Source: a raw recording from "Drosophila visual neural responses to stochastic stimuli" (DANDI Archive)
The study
The authors image neurons of the motion-detection circuit in the optic lobe of living fruit flies viewing visual stimuli. They manipulate single cell types to ask how the timing of excitatory and inhibitory inputs sets the speed tuning of motion detection. T4 cells respond to moving light edges, T5 to dark edges; Mi4 is one of the inhibitory inputs to T4.

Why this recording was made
It is one of many across genotypes, including controls. This female's Mi4 synaptic output is blocked with tetanus toxin. T4 and T5 express GCaMP6f (brighter as calcium rises); two-photon imaging, 930 nm. Left: fluorescence. Right: dF/F against each pixel's 25th percentile in this clip, black -52.1% to white +476.6%, dim pixels damped. The clip covers the first 780 of 12762 raw frames, four averaged per frame: 195 frames, 0 to 59.69 s, about 0.31 s apart, assuming 13 Hz (the series header says 3 Hz). Stimulus type and times are not stored; scale unknown. Frames appear already motion-corrected; 11 strongly shifted raw frames were moved back, so black margins and jumps may occur. Horizontal stripes or uniform flicker are probably stray stimulus light. No bleaching correction; 1 px smoothing.
Question for this clip: does calcium in T4 and T5 change during this minute with Mi4 blocked, and if so where and when?

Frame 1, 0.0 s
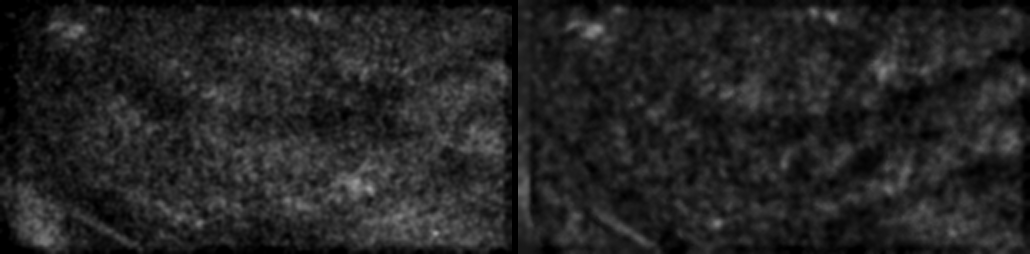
T4 and T5 are the fly's first direction-selective motion neurons. T4 dendrites in the medulla collect light-edge signals and T5 dendrites in the lobula collect dark-edge signals; the axons of both end in four lobula plate layers, one per preferred direction. In other work, T4 receives fast cholinergic excitation from Mi1 and Tm3 and spatially offset inhibition from Mi4, a GABAergic cell (PMC5435463). Motion in the null direction recruits that inhibition early enough to cancel excitation, while motion in the preferred direction lets excitation lead. Here tetanus toxin cleaves synaptobrevin in Mi4 and stops its vesicle release, so T4 must compute without this input but with its other inhibitory partners, such as C3 and CT1. T5 lacks major Mi4 input (PMC6338461) and should be less affected.

The labelled neuropil, probably lobula plate terminals, shows no clear response now: GCaMP6f fluorescence is dim and soft, as if the tissue moved while this frame was collected, and most of the dF/F map sits close to each pixel's baseline. A few small patches, near the upper edges and in the right half, stand modestly higher. They may be terminals with some calcium activity, but one blurred, noisy frame cannot separate that from photon noise or tissue shift. No group of terminals is strongly active above its own baseline. A steady rise caused by losing Mi4 output would be hidden, because it would lift that baseline too.

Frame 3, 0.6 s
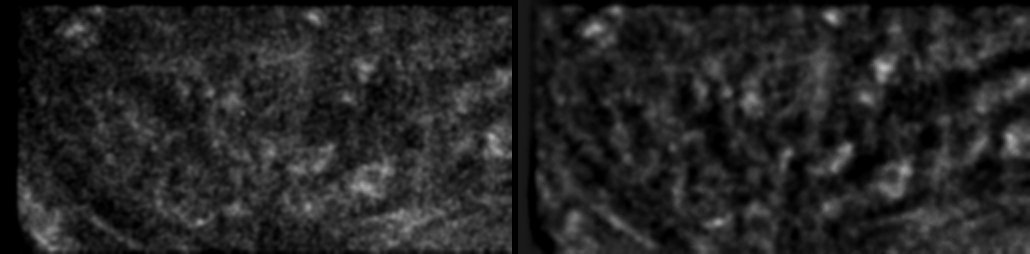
The brain has probably moved under the objective, and no clear calcium response in T4 or T5 can be separated from that movement. By 0.3 s the terminals look sharper and the tissue's left margin has been cut off. Many spots and bands rise together across the neuropil, but most lie right beside dips below baseline, and even a thin strand at the lower left stands out in dF/F. That pairing is what displaced structure produces. Terminals responding to motion should brighten where they sit, as a local patch or a band, without a matching dip.

Several compact, varicosity-like clusters in the right half stay bright from 0.3 to 0.6 s. Some may be active terminals, since GCaMP6f decays over a few hundred milliseconds, but fixed structures brought into new pixels would persist too. Nothing here can be assigned to the loss of Mi4 inhibition.

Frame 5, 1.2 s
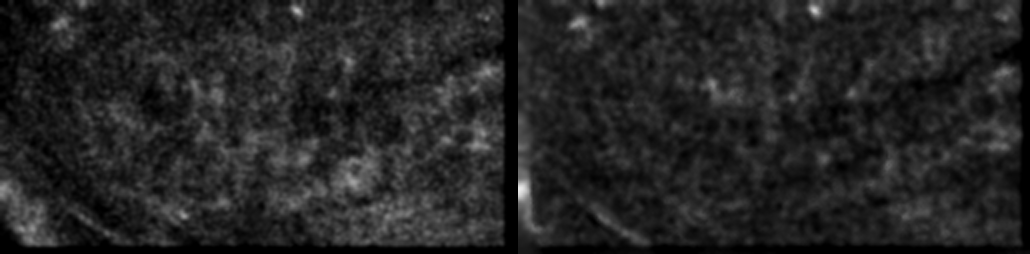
The tissue has slid back nearly into register, and the apparent activity has largely disappeared with the movement, so T4 and T5 show no clear calcium response over this interval. By 0.9 s the paired rises and dips across the neuropil have flattened in dF/F. Yet the large varicosity-like cluster in the lower right half is still bright in fluorescence at 1.2 s while sitting close to its own baseline. That settles the earlier doubt for this cluster: it is probably a terminal or clump of terminals with strong resting GCaMP6f fluorescence, briefly carried onto dimmer pixels, rather than one that was firing.

The spots near the upper edge and the thin strand remain elevated, but they moved with the tissue, so leftover displacement or a focus change could explain them. The bright strip at the left margin is tissue entering pixels that are usually empty. A small central patch is slightly higher at 1.2 s, too weak and brief to call a response. Mi4 block therefore shows no visible effect yet.

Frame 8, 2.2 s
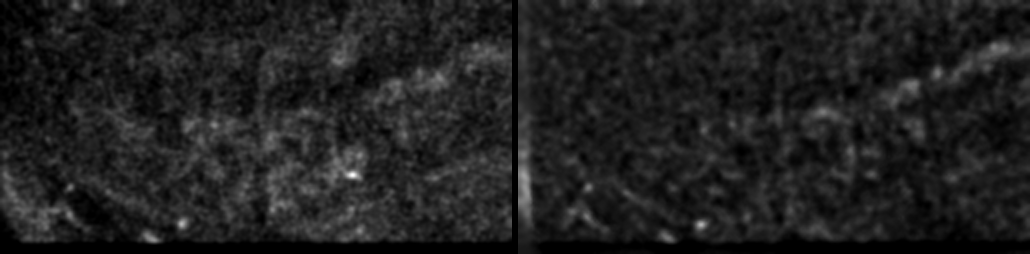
T4 and T5 terminals are still not clearly responding, although the strip along the upper right edge of the neuropil now deserves watching. At 1.8 s nearly all of the neuropil sits close to baseline. By 2.2 s this strip stands out in dF/F as a broken band, roughly the shape expected if one lobula plate layer were excited. But its fluorescent border has also shifted outward into the dark gap beside it, and pixels just inside have dimmed, so movement of the tissue edge is the likelier cause. A true rise should persist once the tissue settles.

The spots near the upper edge and the weak central patch fade by 1.8 s, favouring displacement or focus over sustained firing. The large cluster now contains a sharp bright varicosity with only slight dF/F, so it is probably a terminal with high resting fluorescence there. Nothing yet points to an effect of Mi4 block.

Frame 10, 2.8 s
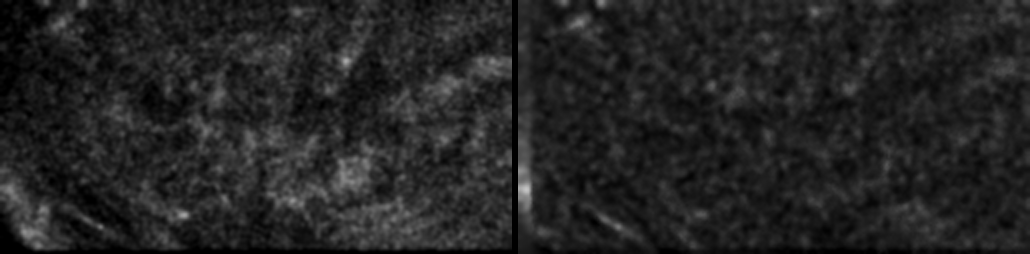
T4 and T5 terminals still show no convincing calcium response, and the upper right strip that looked like a possible layer response is better explained by brain movement. The strip stays raised in dF/F at 2.5 s, while the neuropil border is still displaced into the dark gap, then nearly vanishes by 2.8 s as that border moves back inward. The border itself remains visibly fluorescent, so the terminals there kept their GCaMP6f signal and mainly changed position. GCaMP6f can decay substantially in 0.3 s, so a small real response is not excluded.

The sharp varicosity in the large cluster disappears at the same step, leaving the broader clump; it has probably left the focal plane. The thin strand at the lower left and the spots near the upper left edge become prominent again, much as around 1.2 s, suggesting that the brain has returned towards an earlier position. Nothing here can be attributed to silencing Mi4.

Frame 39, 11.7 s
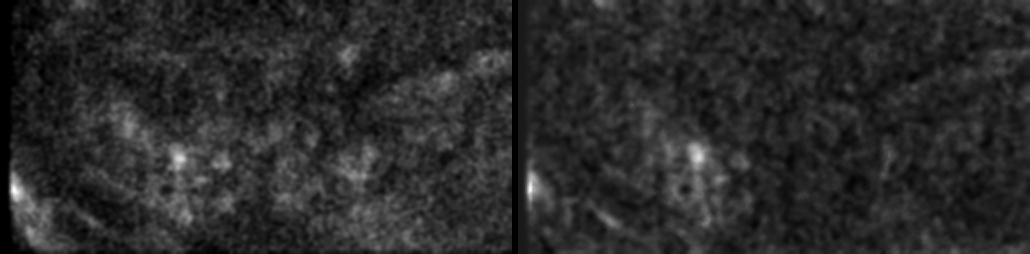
A group of T4/T5 processes in the left-central neuropil raises its calcium at the end of this interval, probably in response to something moving in the visual field. At 11.4 s a faint patch appears near the left side of the neuropil. By 11.7 s the activity lies further toward the centre, where a compact varicosity and a halo of fainter processes around a dark, unlabelled gap brighten in both fluorescence and dF/F, with no matching dip. Compared with other frames in the same plane, the patch stands roughly 240% above its usual level at its brightest point, while most of the neuropil, including the large cluster, stays near baseline. A focal shift alone is therefore a poor explanation, although the tissue did move between 10.8 and 11.7 s. A patch and not a whole layer is what retinotopic terminals should show, since the lobula plate is built of columns that each process one point in space (PMC6361130).

A smaller rise came earlier. A varicosity pair beside the large cluster brightened from 9.2 s, peaked near 9.8 s at about twice its usual fluorescence and faded by 10.5 s, while its surroundings moved little, so it too was probably a calcium transient.

The brain also visited its displaced plane near 5, 8 and 11 s. The upper right band belongs to those visits and is not activity. Neither response can be tied to Mi4 block.

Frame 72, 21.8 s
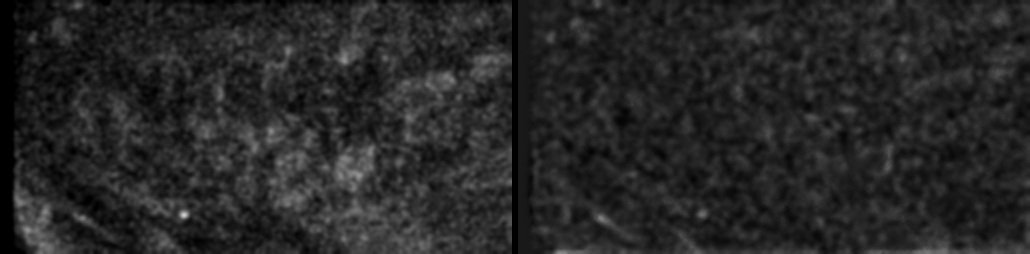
T4 and T5 terminals respond strongly between 11.7 and 15.4 s, as a patch of high calcium that sweeps across the neuropil. From the left-central processes the patch brightens to more than 400% above its usual level at 12.0 to 12.6 s, saturating the display. It then moves along the lower neuropil, crosses the large cluster at 13.5 s, and runs as a row of bright varicosities toward the upper right border by 14.2 s. A further patch near that border is active at 14.8 to 15.4 s. Each site stays bright for only about a second: one falls from about 370% to 17% in 1.2 s, while the next site rises. Neighbouring terminals switching on in turn is what a moving edge should produce in a retinotopic map. The brain changed plane at 13.8 s without interrupting the sweep, so displacement did not create it. Which cells were T4 and which T5 cannot be told, because both carry GCaMP6f, and the stimulus itself is not recorded.

From 16.0 s the neuropil lies near baseline whenever it is in its usual plane. At 17.8 to 18.2 s and 20.9 to 21.5 s the central arc, the upper right border and a bright body at the lower edge appear together, which marks the displaced plane. Within those visits the arc, and a spot near the right border at 18.2 s, still exceed their usual level in that plane, so some weak activity is possible.

T4/T5 terminals therefore still show large, fast responses with Mi4 blocked. T5 could supply part of them, and no comparison of size is possible from this clip.

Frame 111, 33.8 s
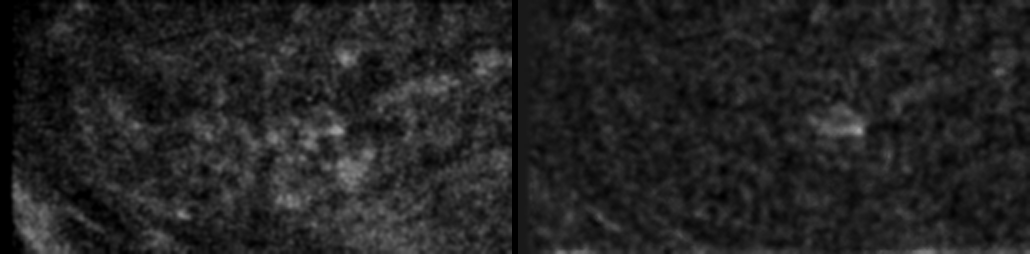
T4 and T5 respond twice more in this interval, and the second response has just begun to run the opposite way. From 23.7 s calcium rises in the left-central processes, passes through the central neuropil at 24.6 s, where it peaks near 290% above its usual level, and reaches the right half by 25.2 to 25.8 s. A second patch near the upper right border is active at the same time, from 24.3 to 25.5 s. This repeats the direction and roughly the speed of the 12 s sweep and looks like terminals being recruited in turn by a moving stimulus, although it is weaker. The brain was in its displaced plane for most of it, but the displaced views at 27.7 and 30.5 s contain no such patches, so the plane alone does not explain them.

At 33.2 to 33.5 s a short, bright process lights up beside the upper right border. The body at the lower edge shows that the brain is displaced again, yet the process is about twice as bright as it usually is in that plane. At 33.8 s it has dimmed, the tissue is back near its usual plane, and a patch beside the central dark gap now stands about 130% above its own level. The step inward from border to centre suggests calcium activity travelling toward the left, along processes above those used by the earlier sweeps. That would fit motion in the opposite direction and perhaps another lobula plate layer, but the layers are not marked here. Nothing yet separates an effect of Mi4 block.

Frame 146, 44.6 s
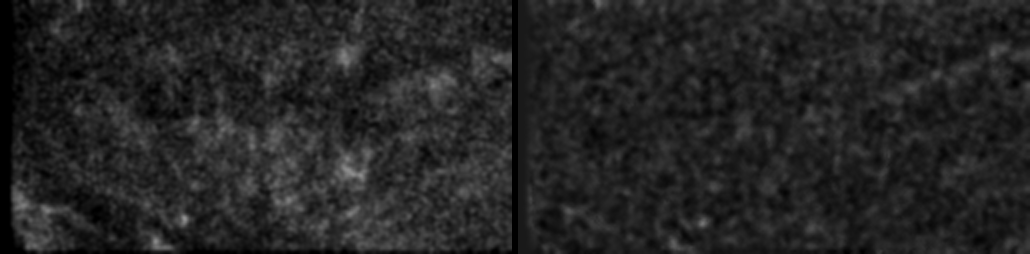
T4 and T5 complete a sweep of calcium toward the left early in this interval and finish it near baseline. The patch beside the central dark gap moves on at 34.2 and 34.5 s, flares at 34.8 s in the left-central processes to about 260% above their usual level, and fades there at 35.1 s. The tissue stays in its usual plane throughout, so these are calcium changes and not a focal shift. The drop from about 220% to 90% and then 20% in successive frames shows that local GCaMP6f signals in these terminals can be nearly gone after 0.6 s. This sweep runs opposite to those near 12 and 24 s and lies above them in the neuropil, as expected if a stimulus moving the other way drives a different set of terminals. Which direction and which layer remain unknown.

A weaker patch in the right half is raised from 36.3 s and peaks at 37.8 s, about 90% above its usual level, before fading by 38.5 s. It persists after the brain returns to its usual plane, so it is probably a small response.

The views at 36.0 to 36.6, 38.8 to 39.4 and 42.2 to 42.8 s, with the upper right border, the body at the lower edge and the sharp varicosity in the large cluster, are the displaced plane. The central arc is nearly twice its usual brightness in that plane at 42.2 s and weakens by 42.8 s while the lower-edge body remains, so a small calcium transient may ride on that visit. None of this shows how Mi4 block alters the response.

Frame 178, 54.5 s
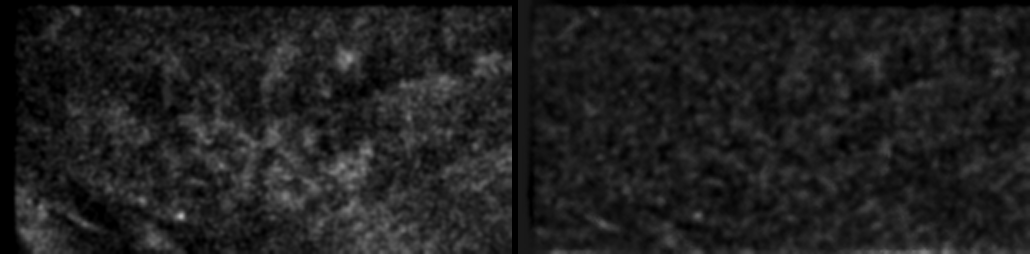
T4 and T5 show another travelling calcium response, from about 45.5 to 47.7 s, and it runs toward the left like the one near 34 s. Beads along the upper right border brighten at 45.5 s, though the brain is then between planes and this first step is less certain. At 46.5 s a varicosity in the central neuropil rises. Activity then moves through the left-central processes at 46.8, 47.1 and 47.4 s and ends in a bright, compact body further left at 47.7 s, almost 270% above its usual level. The tissue is in its usual plane from 46.5 to 47.4 s, so the progression is calcium activity in successive terminals. A small spot below the neuropil also brightens at 46.5 to 46.8 s and stays in place, perhaps an axon or other process active at the same time.

Four sweeps have now been seen, about 10 to 12 s apart, two in each direction. A repeated moving stimulus is the simplest explanation, but its timing is not stored.

After the sweep the terminals stay near baseline. The arc, upper right border and lower-edge body return together at 48.0 to 48.3, 50.8 to 51.1 and 53.5 to 54.2 s. At 53.8 s the row of central varicosities reaches high dF/F, but is no brighter than usual for that plane, so it is displacement. By 54.5 s the usual view is back. Mi4 block has not abolished these travelling responses; whether it changes their size, timing or direction tuning cannot be seen here.

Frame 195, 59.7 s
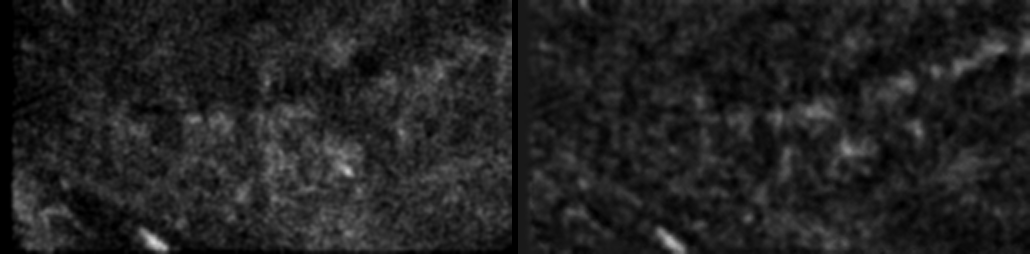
T4 and T5 end the minute without a new calcium response, and the rises at 59.4 to 59.7 s are best explained by the brain returning to its displaced plane. The central arc, upper right border, lower-edge body and sharp varicosity appear together at 56.6 to 57.2 s and are gone by 57.5 s. The terminals then stay near baseline through 59.1 s, and the whole set returns within one frame at 59.4 s. None of these structures is clearly brighter than it usually is in that plane. No patch travels from site to site, as it did in the four calcium sweeps.

In dF/F the arc and border nearly join into a layer-like band, yet the border is no brighter in fluorescence than at 54.5 s. It has mostly moved into the formerly dark gap. These last visits continue a steady rhythm: since about 2 s the brain has gone to this plane and back roughly every 3 s, through quiet periods and sweeps alike. That regularity suggests a body rhythm such as muscle or gut contraction, though no body part is imaged.

Small responses hidden within these visits remain possible. Without stimulus times or a matched control, this clip cannot show how Mi4 block alters motion responses.

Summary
T4 and T5 compute motion direction by comparing inputs offset in space and time; their axons end in the lobula plate layers. In other work, Mi4 supplies GABAergic inhibition to the base of the T4 dendrite, probably delayed by an extra synapse (PMC6338461). Here tetanus toxin blocks Mi4 release, while GCaMP6f reports calcium in T4 and T5.

The neuropil, probably terminals, mostly stayed near its own baseline, broken by four travelling calcium responses. At 11.4 to 15.4 s a patch swept from the left-central processes along the lower neuropil to the upper right border, exceeding 400% above its usual level. A weaker sweep ran the same way at 23.7 to 25.8 s. At 33.2 to 35.1 s and 45.5 to 47.7 s activity ran the opposite way, along processes higher in the neuropil. Small local rises also occurred at 9.2 to 10.5 s and 36.3 to 38.2 s.

Separately, the brain shifted to a displaced plane and back about every 3 s. A central arc, the upper right border and a body at the lower edge then stood out together. The kymograph, taken at the tissue margin, tracks this displacement and not terminal calcium.

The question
Yes. Calcium in T4/T5 terminals changes clearly with Mi4 blocked, mainly as the four sweeps near 12, 24, 34 and 46 s. They are not displacement: neighbouring sites brightened and decayed in turn, much of the activity occurred in the usual plane, and the signal far exceeded the usual brightness of each plane. A stimulus moving across a retinotopic map probably drove them. In a control fly (Mi1 driver, no manipulation) of the same dataset, sweeps occur near the same times and also reverse direction between the 24 and 34 s responses, which supports a shared visual stimulus. Mi4 output is therefore not needed for some T4/T5 motion response to exist, although T5, which lacks major Mi4 input, may supply much of it. T4 and T5 cannot be separated here. Absolute resting calcium, direction selectivity, speed tuning and response size relative to controls remain untested, because stimulus times are missing and the imaged fields differ.

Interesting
1. The displaced plane returned 19 times from 2.2 to 56.9 s, every 3.0 s on average with a standard deviation of 0.4 s, assuming the 13 Hz rate. Proboscis, gut or other muscles could pull on the brain. I am confident of the rhythm, not of its cause. Film the fly's body with a calcium-insensitive red marker imaged alongside.

2. The sweeps in opposite directions took different paths through the neuropil. Terminals in two lobula plate layers, tuned to opposite motion, could explain this. My confidence is moderate for the separate paths and low for the layers, which are not marked. Timed edges in the cardinal directions with a layer marker would test it.

3. The first sweep was much stronger than the second, although both ran the same way. Different contrast polarity (T4 or T5), speed, adaptation or a change of plane could each explain it. I am sure of the difference and unsure why. Light and dark edges at matched speeds, with separate T4 and T5 drivers in Mi4-blocked and control flies, would separate these.

